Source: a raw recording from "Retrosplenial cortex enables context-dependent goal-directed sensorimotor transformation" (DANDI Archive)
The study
Thirsty head-fixed mice learn to lick for water within 1 s of a 3 ms deflection of one whisker, but only during one of two background noises, which alternate every 20 trials. Licking after a 10 ms tone is always rewarded. The authors study how context changes the flow of cortical activity from sensation to movement.

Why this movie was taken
It is one of many task recordings, not chosen for what it shows. Awake female mouse PB186; left dorsal cortex through the cleared skull, widefield; single cells not resolved. jRGECO1a (mouse line inferred): brighter means more neuronal population calcium, but blood volume also alters brightness. One dF/F panel, -3.6% (black) to +8.5% (white), minus each pixel's 25th percentile; no haemodynamic or motion correction. Anterior right, lateral up, midline at bottom; the top right corner is outside the brain and can flicker. 200 frames, 0.15 s each (15 raw frames averaged), 0-29.85 s; pixels 27.8 µm. Brown noise (whisker rewarded). Whisker 2.9 s, no lick response; tone 11.3 s, first lick ~11.6 s, water; whisker 20.1 s, first lick ~20.5 s, water. Other movements are not listed. Approximate atlas positions (x from left, y from top, %): whisker S1 (36,42), whisker S2 (34,26), auditory (26,18), tongue/jaw S1 (61,41), tongue/jaw M1 (74,52), anterolateral motor (80,66), whisker M1/M2 (70,81), retrosplenial (43,90).

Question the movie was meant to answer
Does brightness change around the stimuli and licks, and if so where, when and how do trials differ?

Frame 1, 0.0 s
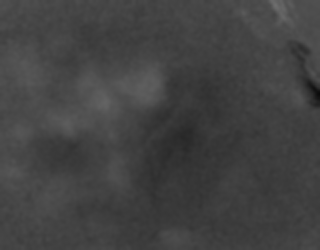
The left dorsal cortex of an awake, thirsty mouse is in quiet ongoing activity, about 3 s before its first whisker stimulus. jRGECO1a reports calcium entering many neurons during spiking, summed over cell bodies and neuropil, so each patch is a population signal, mixed here with uncorrected blood-volume changes. Normally a whisker deflection travels through brainstem and thalamus to whisker S1, then to whisker S2 and whisker motor cortex, while a tone recruits auditory cortex. If the mouse decides to lick, anterolateral motor and tongue/jaw areas help to drive the movement, and tongue contact and jaw movement feed back to orofacial S1. Brown noise tells this mouse that the whisker pays, so the experiment can compare a whisker trial without a lick with a tone and a whisker trial that both end in licking.

At this moment most of the cortex sits near its low baseline. Whisker S1 and cortex just anterior and lateral to it are modestly brighter, and a faint patch lies near the midline, while posterior cortex and a band medial and posterior to tongue/jaw S1 are slightly dimmer. Tongue/jaw and anterolateral motor cortex show no distinct focus. With no listed stimulus yet, this patchiness is probably spontaneous activity or small whisker movements, though slow vascular fluctuations could contribute.

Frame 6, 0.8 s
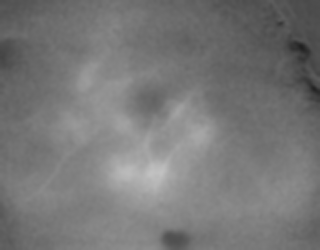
The cortex shifts from quiet to a broad, spontaneous activation, about 2 s before the first whisker stimulus. Calcium rises slightly until 0.5 s, then jumps across most of the dorsal cortex within one 0.15 s frame and is still climbing at 0.8 s. Such a fast step fits population spiking better than blood volume, which usually follows activity more slowly.

The strongest response, about 5% above baseline, lies medial and anteromedial to whisker S1, probably in trunk and limb somatosensory cortex, perhaps reaching posterior parietal cortex. A spot beside whisker S1 brightens at 0.6 s and then fades, while the patch just anterior to whisker S1, bright at 0.0 s, is now relatively dim. Frontal cortex rises only modestly, with no tongue/jaw or anterolateral motor focus that would suggest licking.

A body or limb movement with sensory feedback and arousal is my best guess. Vessels sharpen into bright lines without a dark flank, so a small blood or focus change probably accompanies it; a sideways brain shift would leave one edge dark.

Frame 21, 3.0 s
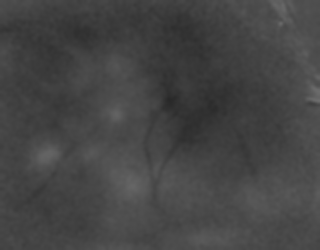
The cortex runs through its spontaneous activation and falls into a quiet trough just as the whisker stimulus arrives. The medial somatosensory focus fades by 1.2 s, but the shared signal climbs to a second, higher peak at 1.5 s and stays raised until about 2.3 s. A patch anterior and lateral to whisker S1 brightens at 2.1-2.2 s. From 2.5 s, still before the stimulus, calcium drops steeply around tongue/jaw S1 and toward tongue/jaw M1. This fits withdrawal of shared excitation as movement or arousal ends, though later blood-volume change may deepen it. In mice trained on a related whisker task, the deflection itself transiently suppresses orofacial cortex (PMC8285666), but here the fall comes first.

At 3.0 s, about 0.1 s after the deflection, a small focus stands out in whisker S1, which was relatively dim at 2.7 s. It is probably the thalamus-driven sensory response, but a similar spot appeared there at about 1.4 s, so one trial cannot prove it. A stronger focus farther posterior, probably in visual cortex, shows that ongoing activity continues. S2 is only faintly raised, and orofacial and anterolateral motor areas stay low, consistent with no lick.

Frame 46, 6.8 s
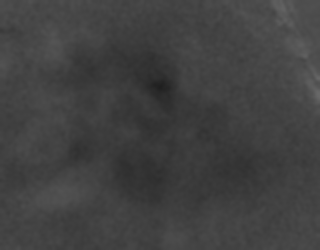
The cortex goes through a second broad activation, too late and too widespread to be a simple echo of the whisker deflection. At 3.6 s calcium is slightly raised in frontolateral cortex, including tongue/jaw M1, while medial posterior cortex is low; at 3.9 s probable visual cortex drops briefly into a compact dark patch. From 4.2 s calcium climbs between whisker S1 and tongue/jaw S1, peaking at 4.5 s, 1.6 s after the deflection, with both areas about 3% above baseline. Visual and retrosplenial patches join by 4.8 s. This order suggests spontaneous whisking or facial movement with sensory feedback, then arousal; with no lick listed, orofacial activation alone does not mean licking.

The shared rise then breaks into separate patches. The strongest flares just anterior to whisker S1 at 5.1 s, within one 0.15 s step, and fades over about half a second, beside a weaker patch between tongue/jaw and whisker motor areas that returns until 6.2 s. An auditory patch appears at 5.6 s, despite no tone. By 6.8 s most of these have faded, and cortex anterior to whisker S1 is darkest. Reduced spiking probably explains much of this, although vessels turning from dark to bright suggest that blood contributes.

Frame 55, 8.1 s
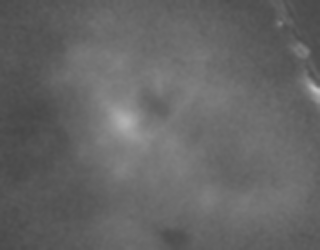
The cortex passes from scattered local activity into a third broad activation, still with no listed stimulus or lick. Calcium rises first in posterior, probably visual, cortex at 6.9 s, then in a compact auditory focus at 7.2 s that fades over the next half second. The tone is still 4 s away, so this focus, like the one at 5.6 s, is probably spontaneous, although an unlisted sound is possible.

By 7.5-7.7 s, patches encircle whisker S1 and a weaker patch appears near tongue/jaw S1. Both strengthen sharply at 7.8 s, with a broad rise across frontolateral cortex. By 8.1 s, the strongest focus lies just medial and anterior to the whisker S1 reference point, while posterior cortex lags. Linked whisker and orofacial recruitment suggests whisking or facial movement with sensory feedback, as at 4.2 s. The speed favours spiking over blood volume, though brain motion may contribute, because contrast at the frontal brain edge changes at the same time.

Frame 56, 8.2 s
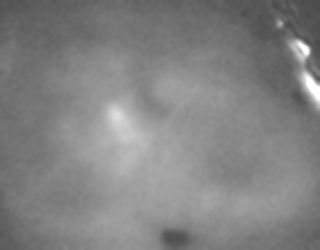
The third activation becomes cortex-wide within one 0.15 s step, still with no listed stimulus or lick. Posterior and retrosplenial cortex, which lagged at 8.1 s, now brighten strongly, so local sensory activity has given way to a shared rise in population calcium. Its speed favours spiking over a slower blood-volume response.

Whisker S1 remains the hottest site: its peak shifts slightly posterolaterally, closer to the reference point, while a tail extends anteromedially toward a weaker patch in probable trunk or limb cortex. Cortex anterolateral to whisker S1 and a medial frontal band including whisker M1/M2 are also raised, whereas tongue/jaw and anterolateral motor areas form no distinct focus.

This pattern fits whisking with body movement better than licking. Sensory feedback probably drives the focus, while arousal-related neuromodulation and thalamocortical input could lift the whole sheet. The frontal brain edge brightens too, so brain motion may add to the rise.

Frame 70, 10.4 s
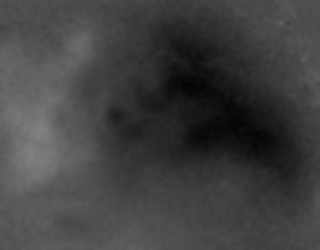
The third activation spreads to visual cortex, breaks into local patches, then frontolateral cortex falls into a deep trough about 1 s before the tone. At 8.4 s probable visual cortex jumps from about 2% to 5-6%, overtaking whisker S1, and the shared signal peaks. By 8.6 s both are falling beside a small medial, probably limb or trunk, focus. Separate patches then come and go around whisker S1 and orofacial cortex until 9.6 s, while a small dark hole opens inside the visual patch.

By 10.1 s calcium has dropped in a band through tongue/jaw S1 and M1, and by 10.4 s the trough deepens and reaches whisker S1, as visual cortex, bright again at 9.9-10.1 s, weakens. An auditory patch persists without a tone, so it is probably spontaneous. The band appears while the frontal edge is steady, so a new brain movement is unlikely to cause it; sensorimotor cortex more probably lost shared excitation, as proposed at 2.7 s. Delayed blood-volume increase may darken the former whisker S1 focus, but it poorly explains the deepest loss in orofacial cortex, which was never the hottest site.

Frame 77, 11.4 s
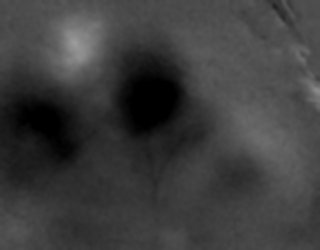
Auditory cortex responds to the tone while much of the surrounding cortex is still unusually quiet. A compact auditory focus appears at 11.4 s, within about 0.15 s of the tone and before the first listed lick. The patch there at 10.4 s had faded by 10.7 s, so this is a new response, probably driven through auditory thalamus, although earlier spontaneous foci make one trial inconclusive.

Before the tone, the silence widens. Orofacial and frontal cortex stays near its lowest from 10.5 to about 10.9 s, probable visual cortex falls from bright to the display floor by 10.8 s, and at 10.9-11.0 s the whole dorsal cortex is at its quietest, about 2.5% below baseline on average. Frontal cortex recovers from 11.1 s, leaving silent patches in visual cortex and between whisker and tongue/jaw S1. This suggests synchronised pauses in spiking, as in quiet wakefulness, with possible blood-volume darkening. At 11.4 s visual cortex begins to rebound, perhaps as the tone raises arousal.

Cortex near tongue/jaw M1 and anterolateral motor cortex is modestly raised, but that rise began by 11.1 s, so it is not clearly lick preparation. Changing contrast at the frontal edge suggests some brain motion.

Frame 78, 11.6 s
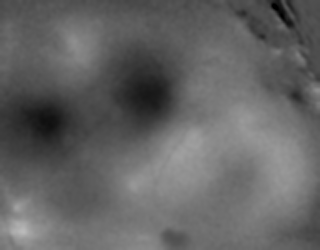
The tone response gives way to broad activation of frontal and sensorimotor cortex around the first lick (~11.6 s). Within one 0.15 s step, calcium rises in an arc through tongue/jaw M1 and anterolateral motor cortex, and more steeply in a band medial to tongue/jaw S1, probably limb and trunk cortex. The auditory focus stays about as bright but stands out less as its surroundings rise.

This fits a learned licking response: frontal motor areas engage while postural and limb movement adds feedback and arousal. With 0.15 s frames, the command cannot be separated from its consequences. Tongue/jaw S1 rises without a sharp focus, so strong tongue-contact feedback is not yet evident.

The silent patches in probable visual cortex and between whisker and tongue/jaw S1 shrink but persist, so excitation is not uniform. The speed favours spiking over blood volume for the frontal and limb rise. A patch at the posterior midline jumps by about 4% in the same step, but a calcium-insensitive tdTomato mouse shows an equally abrupt medial posterior rise around a tone-evoked lick, so this patch may be blood or movement. The altered frontal edge also points to brain motion.

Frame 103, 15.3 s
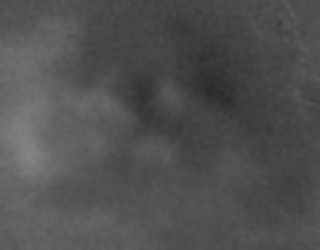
The cortex moves from licking-related activation back to spontaneous, local activity. From about 11.8 s, roughly 0.2 s after the first lick, a focus missing at 11.6 s grows just posterolateral to tongue/jaw S1 and stays strong until 12.6 s, joined to raised tongue/jaw M1 and anterolateral motor cortex. This fits repeated licking for water, with tongue and jaw feedback reaching S1 while motor areas stay engaged. Meanwhile whisker S1, S2 and auditory cortex sit near baseline, the auditory focus having faded by 12.0 s, as expected after a 10 ms tone. The silent patch in probable visual cortex has filled in, while the one between whisker and tongue/jaw S1 weakens slowly.

Probable limb and trunk cortex then fires a short burst at 13.1-13.2 s, more than 2% above its earlier level, suggesting another posture or limb movement. Frontolateral calcium declines by 13.5 s as the frontal edge settles, so licking probably wanes, though later licks are not listed.

Cortex in and anterior to whisker S1 brightens at 14.0-14.1 s, followed at 14.4-14.7 s by a ring, then a strong posterior arc, through probable visual cortex and cortex near the auditory reference. With no listed stimulus, this is probably spontaneous. By 15.3 s it has mostly faded, and cortex around tongue/jaw S1 is lowest, another post-movement trough.

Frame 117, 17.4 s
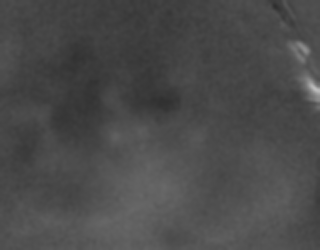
The cortex passes through another deep silent phase, second only to the one just before the tone, about 4 s after the first lick and with no listed stimulus. At 15.6 s calcium collapses in a band through tongue/jaw S1 and M1, while probable visual cortex is still raised. By 16.1 s that visual patch has dropped to the display floor, posterior retrosplenial cortex is low too, and the frontal trough has shifted toward whisker S1. Orofacial cortex recovers only partly by 16.5 s and is back near baseline by 16.8 s, while the visual patch fills in slowly until about 17.1 s.

This frontal-then-posterior order repeats the 10.4-10.8 s sequence, strengthening the idea of quiet-wakefulness pauses: neurons probably fall silent together as recurrent excitation and arousal drive drop. Spontaneous up and down states do occur in quietly awake mouse cortex (PMC5444901). Falls within about half a second are hard to explain by blood volume alone.

A focus in and just anterolateral to whisker S1 appears at 16.8 s, peaks at about 17.0 s and fades by 17.4 s, when medial, probably limb and trunk, cortex rises modestly. The frontal edge flashes, suggesting movement is starting.

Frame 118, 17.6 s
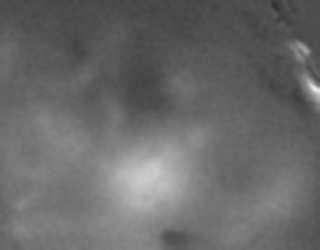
The cortex leaves its silent phase through a focal burst in medial somatosensory cortex, about 2.5 s before the next whisker stimulus. Within one 0.15 s step, the faint rise medial and anteromedial to whisker S1, probably limb and trunk cortex, becomes a strong focus, from about 1% to 6%. Probable visual cortex and a medial frontal band near whisker M1/M2 rise more weakly, and a small patch appears just medial to tongue/jaw S1.

The focus resembles the one at 0.8 s, so this is probably another spontaneous body or limb movement. The frontal edge had already changed at 17.4 s, before the calcium jump, which fits movement followed by sensory feedback, although motor drive and arousal could contribute. Whisker S1 rises only modestly and tongue/jaw M1 shows no focus, making whisking or licking less likely as the main cause.

Cortex between whisker and tongue/jaw S1 remains relatively dark, so recovery is uneven. The jump is too fast and local for blood volume alone, and a compact focus deep inside the cortex is not what brain motion at the edge would produce.

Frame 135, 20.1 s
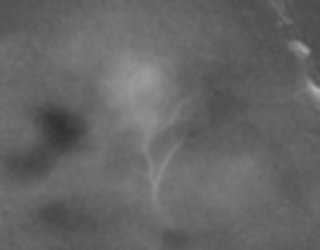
The cortex moves from the medial somatosensory burst through posterior activation to a local silence as the second whisker stimulus arrives. The probable limb and trunk focus strengthens to about 7% by 18.0 s and stretches toward probable forelimb cortex beside tongue/jaw S1, which peaks at 18.2-18.5 s, consistent with sensory feedback from a continuing body movement. At 18.9 s probable visual cortex becomes strongly active within one step while the limb focus fades, mostly gone by 19.1 s.

The visual patch weakens by 19.6 s as a new focus grows just anterior to whisker S1, peaking near 4.7% just before the stimulus. At 20.1 s the visual patch has become dark, so neurons there probably fell silent together. The patch near whisker S1 is weaker and slightly more lateral; because it predates the deflection, it is not clear evidence of a whisker response. Orofacial and anterolateral motor cortex show no lick-related focus yet.

The vessels sharpen while the limb focus is still bright, from 18.8 s, and evenly on both sides. A blood or focus change with movement therefore fits better than a blood response long delayed after the focus or a sideways brain shift.

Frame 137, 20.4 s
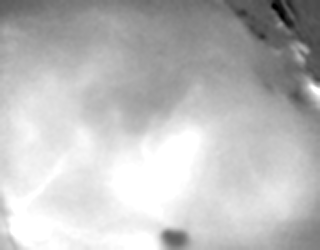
The second whisker stimulus first recruits whisker cortex, then a cortex-wide activation begins around the first lick (~20.5 s). At 20.3 s, a compact focus missing at 20.1 s appears at whisker S1, at the same site as the spot at 3.0 s, and a patch brightens near whisker S2. This fits thalamus-driven input spreading from S1 to S2, although the older patch nearby complicates S2. A medial frontal band near whisker M1/M2 and a patch in probable trunk or limb cortex also rise.

One 0.15 s step later, S1 and S2 hold at about 5% but no longer stand out, as limb and trunk cortex saturates the display, the average passes 5.5% and the silent visual patch fills in. Anterolateral motor cortex rises clearly, but tongue/jaw areas form no sharp focus.

As at 11.6 s, posture, limb feedback and arousal probably accompany the lick command, here more strongly. Limb and trunk cortex is also recruited before licking in a related delayed task (PMC8285666). The no-lick whisker trial had an S1 focus without this rapid expansion. The speed favours spiking over blood volume in limb and frontal cortex. The posterior midline also saturates, but that zone brightens equally abruptly in a calcium-insensitive mouse, so blood or movement may contribute there.

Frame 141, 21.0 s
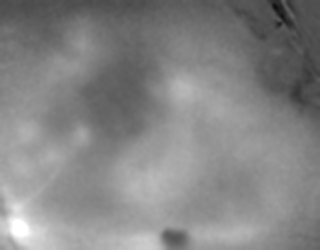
The cortex-wide burst collapses within half a second, leaving weaker orofacial activity as the mouse probably drinks. Probable limb and trunk cortex stays saturated at 20.6 s, contracts to its posterior, probably trunk, part by 20.7 s, and loses most of its focus by 21.0 s. The initial movement and arousal drive therefore seems brief, with indicator decay smoothing its end.

A focus just posterolateral to tongue/jaw S1 stands out from 20.9 s, mainly because it holds while neighbours dim. As at 12.2 s, it fits repeated tongue and jaw feedback. Whisker S1 instead becomes a dark island reaching toward S2. Inhibition after its response could do this, but whisker S1 and S2 were also dim beside bright orofacial cortex after the tone-evoked lick, with no deflection, so suppression linked to licking is at least as likely; blood volume could deepen it. An auditory patch emerges without a tone, perhaps reflecting water-delivery sound.

A posterior midline patch, joined to a vessel, stays saturated while the rest of the burst fades, as it also outlasted the tone-evoked burst, so it is probably largely vascular or movement-related.

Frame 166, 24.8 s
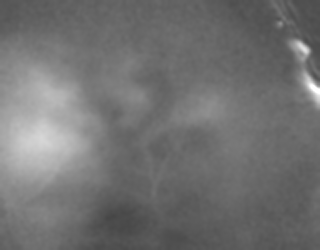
The cortex leaves its licking-related state and returns to local spontaneous activity that moves from limb to visual areas. Probable limb and trunk cortex first rebounds at 21.2-21.3 s, to more than 5%, suggesting a second posture or limb movement; by 21.6 s calcium has fallen widely. The orofacial focus weakens until it barely stands out at 22.8 s, so tongue and jaw feedback is probably waning. The dark island in whisker S1 and S2, deepest at about 21.6 s, largely fills in by 22.2 s, as expected if suppression wears off.

Limb and trunk cortex reactivates from 22.2 s, jumps to 6-7% at 22.7 s alongside an auditory patch, and holds that level with brief dips until about 23.3 s, without a listed stimulus. By 23.6 s it has broken up, leaving a patch in probable forelimb cortex, while visual cortex, already raised, forms a sharp focus. Visual activity then spreads and persists to 24.8 s as retrosplenial cortex dims. This repeats the limb-to-visual order of 17.6-18.9 s, suggesting another body movement followed by a posterior-dominated resting state.

Forked vessels brighten while the limb focus is still strong, so this is not simply a delayed blood response; a blood or focus change during movement fits better.

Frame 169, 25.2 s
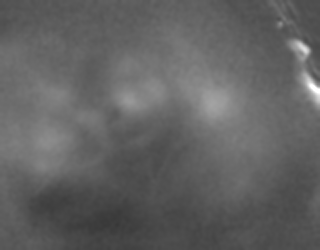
The cortex shifts its spontaneous activity from visual to whisker and orofacial areas, with no listed stimulus or lick. The probable visual activity, still strong at 24.8 s, loses most of its brightness by 25.2 s, splitting into weak patches. Because jRGECO1a decays over hundreds of milliseconds, spiking there probably fell faster than this fade. Medial posterior cortex and the former limb area also darken.

Meanwhile, two foci already faintly present at 24.8 s grow: one beside whisker S1, with a less steady patch anterolateral to it, and one at the anterior edge of tongue/jaw S1, toward tongue/jaw M1. A weak medial frontal patch between anterolateral and whisker motor cortex peaks at 25.1 s, perhaps through sensorimotor coupling.

Small whisker or facial movements could drive this pattern, but the frontal edge stays steady, unlike in the broad activations. Internally generated activity is therefore equally plausible, and brain motion a weaker explanation.

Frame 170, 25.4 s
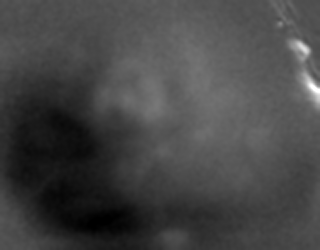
Posterior cortex falls abruptly into a silent phase, with no listed stimulus or lick. Within one 0.15 s step, calcium across probable visual cortex drops by about 5%, from moderately raised to near the display floor, and the already dim medial posterior cortex, toward retrosplenial, deepens with it. Recurrent excitation probably failed across the area at once, as in quiet-wakefulness pauses. Blood volume is too slow to explain the drop, and the steady frontal edge argues against brain motion. The fall is steeper than expected from jRGECO1a, whose signal takes about 0.4 s to halve in single visual cortex neurons (PMC4846379), so a sudden stop in spiking may not be the whole cause; faster local calcium removal or an undetected optical change remains possible.

The rest of the cortex slips by only about 1-1.5%. The whisker S1 focus softens, leaving a weak patch just anterior to it, and the focus toward tongue/jaw M1 dissolves into diffuse activity. Limb cortex dims slightly rather than taking over. This brief orofacial activity therefore gives no sign of licking.

Frontal cortex stays near mid-level, so the frontal-then-posterior order at 10.4 and 15.6 s is not a fixed rule: posterior cortex can fall silent first.

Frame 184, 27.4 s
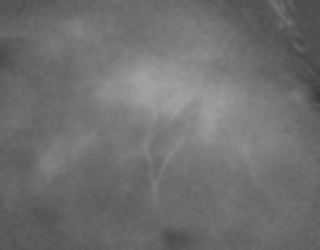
The cortex recovers from its posterior silence region by region, then enters another broad activation centred on whisker and orofacial cortex, with no listed stimulus or lick. By 25.6 s medial posterior cortex has rebounded while probable visual cortex stays silent, reaching the display floor at 25.8-26.0 s. By 26.1 s that silence lifts, as a new dark patch replaces the focus anterior to whisker S1. At 26.4 s visual cortex is active again, beside a small, probably trunk or posterior parietal focus, while frontal cortex is low. Excitability thus seems to return locally rather than everywhere at once.

The frontal edge changes by 26.7 s, as cortex in and anterior to whisker S1 begins to rise. A strong patch there follows by 27.2 s, and by 27.4 s calcium is raised widely, including near tongue/jaw S1. This order suggests whisking or facial movement with sensory feedback and arousal.

Forked vessels sharpen again with the broad rise, though no strong limb focus came just before. They brighten evenly on both sides, so a blood or focus change accompanying the shared activation fits better than a delayed response to local limb activity or a sideways brain shift.

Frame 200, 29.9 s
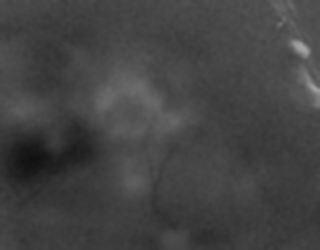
The cortex passes through one last body-movement-like activation, then falls broadly quiet as the recording ends. The activity around whisker S1 narrows by 27.9 s to a focus between whisker and tongue/jaw S1, peaking near 5% at 28.1 s, then gives way to probable visual cortex by 28.2-28.7 s, where a vessel overlies part of the signal. By 29.1 s a strong band spans probable forelimb to hindlimb or trunk cortex, with a raised medial frontal area. The frontal edge had changed one frame earlier, which suggests body movement with sensory feedback. Visual activity precedes this limb activity, so the earlier limb-to-visual order is not fixed.

By 29.4 s the limb burst has collapsed, leaving weak foci there and beside tongue/jaw S1, probably facial feedback or an unlisted lick. At 29.9 s visual cortex has gone dark, though less completely than at 25.8 s, while an arc around whisker S1 stays modestly active, so the silence is partly local. Shared excitation probably failed. Vessels turn dark with the wider fall, as they did at 3.0-3.5 s, so blood probably deepens it, and the still-altered frontal edge leaves room for some brain motion.

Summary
Awake cortex combines sensory input, ongoing activity and movement feedback; jRGECO1a reports the summed calcium of many neurons, mixed here with blood-volume changes and brain motion. Broad or focal activations without listed events came at 0.8-1.5, 4.5, 5.1, 8.2-8.4, 17.6-18.0, 22.7-23.3, 27.4-28.1 and 29.1 s, probably from whisking, body movement and arousal. Between them, regions fell nearly silent, most deeply and widely at 10.9 s, again at 15.6-16.1 s, and in posterior cortex at 25.4-26.0 s.

The first whisker deflection (2.9 s) was followed by a small whisker S1 focus and no lick. The tone (11.3 s) was followed by an auditory focus at 11.4 s, then frontal, limb and trunk activation around the first lick (11.6 s). The second deflection (20.1 s) was followed by S1 and S2 activity at 20.3 s, then a near cortex-wide burst at 20.4 s. Foci beside tongue/jaw S1 at 11.8-12.6 s and from 20.9 s fit feedback from drinking. Limb and trunk cortex flared again after both licks (13.1, 21.3 s) before local spontaneous activity resumed.

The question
Partly. Brightness changes in the expected places: whisker S1 at 3.0 s, auditory cortex at 11.4 s, whisker S1 and S2 at 20.3 s. Both lick trials then show anterolateral motor cortex rising with limb and trunk cortex (11.6, 20.4 s) and later a tongue/jaw S1 focus. The no-lick trial lacks this rapid expansion; its broad rise, peaking at 4.5 s, came too late to be tied to the stimulus. However, stronger foci arise at the same whisker S1 site without a stimulus (8.2, 23.6 s), and the auditory focus is matched by a spontaneous one at 5.9 s. Each trial type occurs once, and 0.15 s frames cannot separate lick command from feedback. Motion and blood volume are uncorrected: a calcium-insensitive tdTomato mouse in this task also shows abrupt edge, vessel and posterior midline changes around licks, so those parts of the bursts are not secure. There is no other context for comparison.

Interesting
1. Probable visual cortex repeatedly drops into a compact dark patch on its own (3.9, 10.8-11.4, 16.1, 25.4-26.0 s, more weakly at 20.1 and 29.9 s). Another recording of this mouse shows similar drops; the one tdTomato recording checked shows no comparably deep compact patch. Local synchronised pauses in spiking during quiet wakefulness could explain this. I am moderately sure the drops are neural, less sure of the mechanism, because the 25.4 s fall is faster than jRGECO1a's usual decay. Silicon probes there, with pupil and haemodynamic recording, would test it.

2. Whisker S1 becomes a dark island reaching toward S2 after the rewarded whisker response (21.0 s), filling in by about 22.2 s. Whisker cortex is also relatively dim after the tone-evoked lick and around licks in three other jRGECO1a mice, but not in the tdTomato mouse. This favours suppression linked to licking over inhibition left by the whisker response; blood volume still competes. Confidence is moderate for the pattern, low for the cause. Trial averages with haemodynamic correction, comparing whisker and tone hits, and recording interneurons, would help.

3. Limb and trunk cortex is recruited more strongly than tongue/jaw cortex as licking begins (11.6, 20.4 s), resembling spontaneous bursts (0.8, 17.6 s). The mouse may shift posture as part of its decision to lick. I am fairly sure of the pattern, unsure of the cause. Limb video or EMG, and regressing movement out, would test it.

